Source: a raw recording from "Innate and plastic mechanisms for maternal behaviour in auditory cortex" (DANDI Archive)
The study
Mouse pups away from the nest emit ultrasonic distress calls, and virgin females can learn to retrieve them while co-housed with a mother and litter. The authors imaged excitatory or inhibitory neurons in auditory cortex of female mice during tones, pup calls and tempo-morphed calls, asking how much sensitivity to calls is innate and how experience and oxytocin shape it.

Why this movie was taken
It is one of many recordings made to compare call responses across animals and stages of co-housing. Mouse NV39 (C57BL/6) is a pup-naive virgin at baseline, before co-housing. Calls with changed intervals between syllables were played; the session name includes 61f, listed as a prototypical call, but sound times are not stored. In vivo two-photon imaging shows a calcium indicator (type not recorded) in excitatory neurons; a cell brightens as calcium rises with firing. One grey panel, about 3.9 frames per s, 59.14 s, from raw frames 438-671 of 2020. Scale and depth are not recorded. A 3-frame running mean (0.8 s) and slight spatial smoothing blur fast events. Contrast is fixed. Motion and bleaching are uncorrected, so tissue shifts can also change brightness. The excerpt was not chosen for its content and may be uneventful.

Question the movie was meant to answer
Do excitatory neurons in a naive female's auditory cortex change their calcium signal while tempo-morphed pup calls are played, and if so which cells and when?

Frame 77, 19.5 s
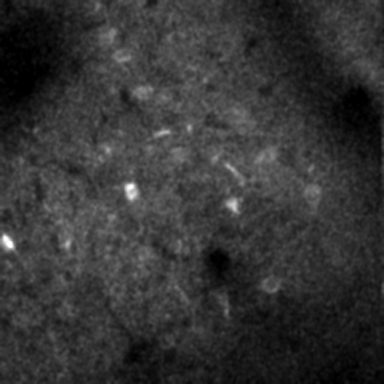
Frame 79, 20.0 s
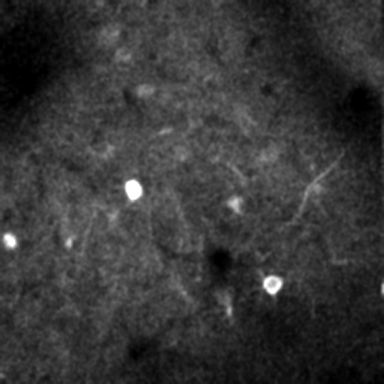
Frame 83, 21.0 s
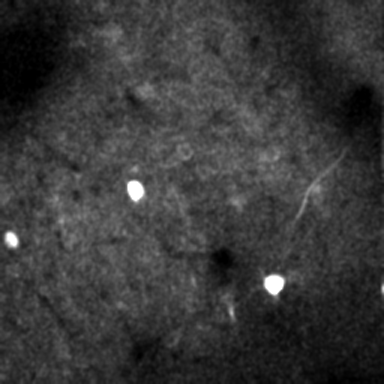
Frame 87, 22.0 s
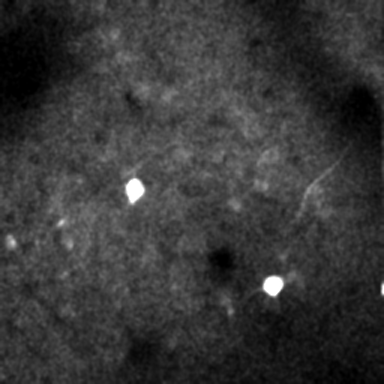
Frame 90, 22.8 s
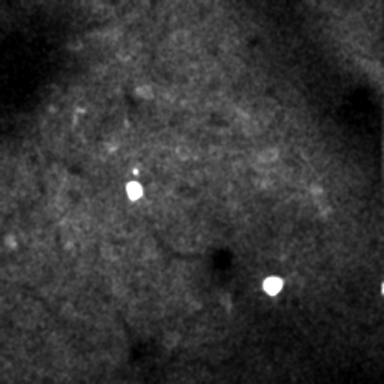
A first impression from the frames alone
Three distant neurons reach very high calcium together as the tissue slides, then take many seconds to recover. Frames: the tapered soma saturates by about 19.7 s, the ring-shaped cell is intense by 20.0 s, and a third body lights up in the same step, while upper somata and the pyramidal-shaped cell change little. All stay saturated to about 23 s, and the ring-shaped cell is a faint ring again only by 33 s. The tissue slides sideways at onset, and over half the ring cell's signal is lost before it slides back. My summary records the ring cell saturating with a similar slide in a second recording of this field. Inference: a sparse ensemble tied to movement, arousal or sound, or abnormal prolonged firing. A lasting change of plane could exaggerate the brightness.

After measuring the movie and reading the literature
Brain cells flare as the tissue suddenly shifts
In a mouse's hearing cortex, three widely spaced nerve cells brightened strongly within half a second of a sudden sideways tissue shift and dimmed over several seconds; only one of them could be shown to do so again, at one matching shift in a second recording, and what caused it was not recorded.

First, what could not be tested: the cause. No sound times, camera, wheel, pupil trace or second colour exist, so movement, arousal and sound cannot be separated. And the test that could be run on the 'three neurons together' claim came out against it: in the second recording of this field, at a slide of the same size and direction, the tapered cell did not rise, and the edge cell is out of view.

What is seen holds. Three of three named bodies reach half their peak at frames 78, 79 and 80, and stay above half maximum for 6.9, 6.7 and 4.4 s. The rise is at least 5-fold and 14-fold in the tapered and ring cells. The tissue slides by about 5 px at that moment. They are not alone: 4 of 21 somata placed by eye rise by more than 300 units, besides the edge cell.

Processing: the fixed contrast clips and so makes the flat plateau; the 3-frame mean (5 in the second recording) blurs order by about a frame or two; the excerpt is 232 of 2020 frames, so rates of slides and bursts are unknown. None of these creates the bursts. A change of plane does occur, since image similarity falls and a diagonal process appears at peak displacement, and it may change peak size. It is not the main cause: neighbouring cells dim, the ring is visible before and after, and ring and tapered cells lose half their signal with 4.0 px of displacement still present. The edge cell brightens while being moved outward.

The ring cell is the one part that repeats: 2 of 2 large slides, with its rise following slide speed at zero lag (0.66, 0.63; the smallest fraction that the shift test can give, 0.022 each). It is the only one of 21 shared somata to rise at both. Against this, a smaller slide gave a rise of only 99; smaller rises occur at f136 and f210-216 of the main movie without a large slide; the two events were chosen after the fact; and across the six slides in all movies event onsets cluster clearly at one and borderline at another.

Best reading: a real sparse calcium burst, coincident with a slide. A link to movement, startle or arousal is inferred for one cell at about 55 %, and for the trio at about 20 %. Abnormal firing is unlikely.

The source paper could not be opened and the record is silent. Twitch-linked subsets of excitatory neurons in mouse auditory cortex are already known (PMC13326863), so what is left is one cell with two events: a new case of a known kind.

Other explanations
1. Plane change as main cause of brightness: about 5 %. It does occur: patch correlation 0.72 in f79-86 against 0.87-0.89 in quiet windows, a diagonal process seen only near peak displacement in both recordings, static cells dimmed. It may alter peak sizes. It cannot give 10-14-fold rises or decay at held displacement.
2. Sound-evoked firing, with or without a sound-evoked movement: about 35 %, overlapping with the best explanation. Some small cells and neurites rise at f76-77, about a frame before the slide is clear, but the running mean (3 frames; 5 in rec_15980981) makes that order unreliable. Untestable without sound times.
3. Chance overlap of spontaneous bursts with the slide: about 35 % for the trio, about 15 % for the ring cell. Most slides show no clustering of events.
4. Abnormal or epileptiform firing: about 3 %; few cells, seconds long, unlike the brief, broad events of PMC5604087. No electrical recording to test it.
5. Display clipping creates the flat 'saturated to 23 s' plateau, not the event.

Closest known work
Nearest: PMC13326863 (passages opened). Layer 2/3 excitatory neurons of mouse auditory cortex, two-photon: a subset is modulated by spontaneous whisking twitches with whole-body movement and pupil dilation; sounds evoke near-identical movements, to which many respond differently. Same: sparse excitatory subset, same area, brief movement. Differs: behaviour was filmed; here movement is only inferred. Left as new: one cell, two events, seconds-long and display-saturating, during pup-call playback.
Others:
- PMC10499203 (passages opened): locomotion raises ongoing auditory-cortex activity, with diverse single-cell effects; treadmill running.
- PMC6751373 (passages opened): heterogeneous unit changes with movement, reduced on balance.
- PMC7318612 (passages opened): axial motion mimics activity, mainly in sub-micron boutons.
- PMC5604087 (passages opened): aberrant GCaMP events, brief and broad.
- PMC8387235 (passages opened): same research topic, photometry; nothing on this.
- PMC11452489 (opening only): plateau depolarisations; a possible mechanism only.

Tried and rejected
- Plane change as sole cause: rejected (static cells dim; decay at held displacement).
- Edge cell slid into view: rejected (tissue moved it outward).
- Nuclear filling as a sign of damage: centre/rim 0.81-0.86 before and at f79, 1.14 at f100-104, 0.87 later; clipping or tilt can explain it.
- Recovering sound times from neuropil rhythm: no stable period.
- Recurrence of the trio, and slide-linked activity in other mice: not found.
- Counting ring rises over 300 units away from slides: 12 of 140 and 3 of 160 windows, some of which run into the excluded slide; the clean ones are the small late rises at f136 and f210-216, which count against strict slide dependence.

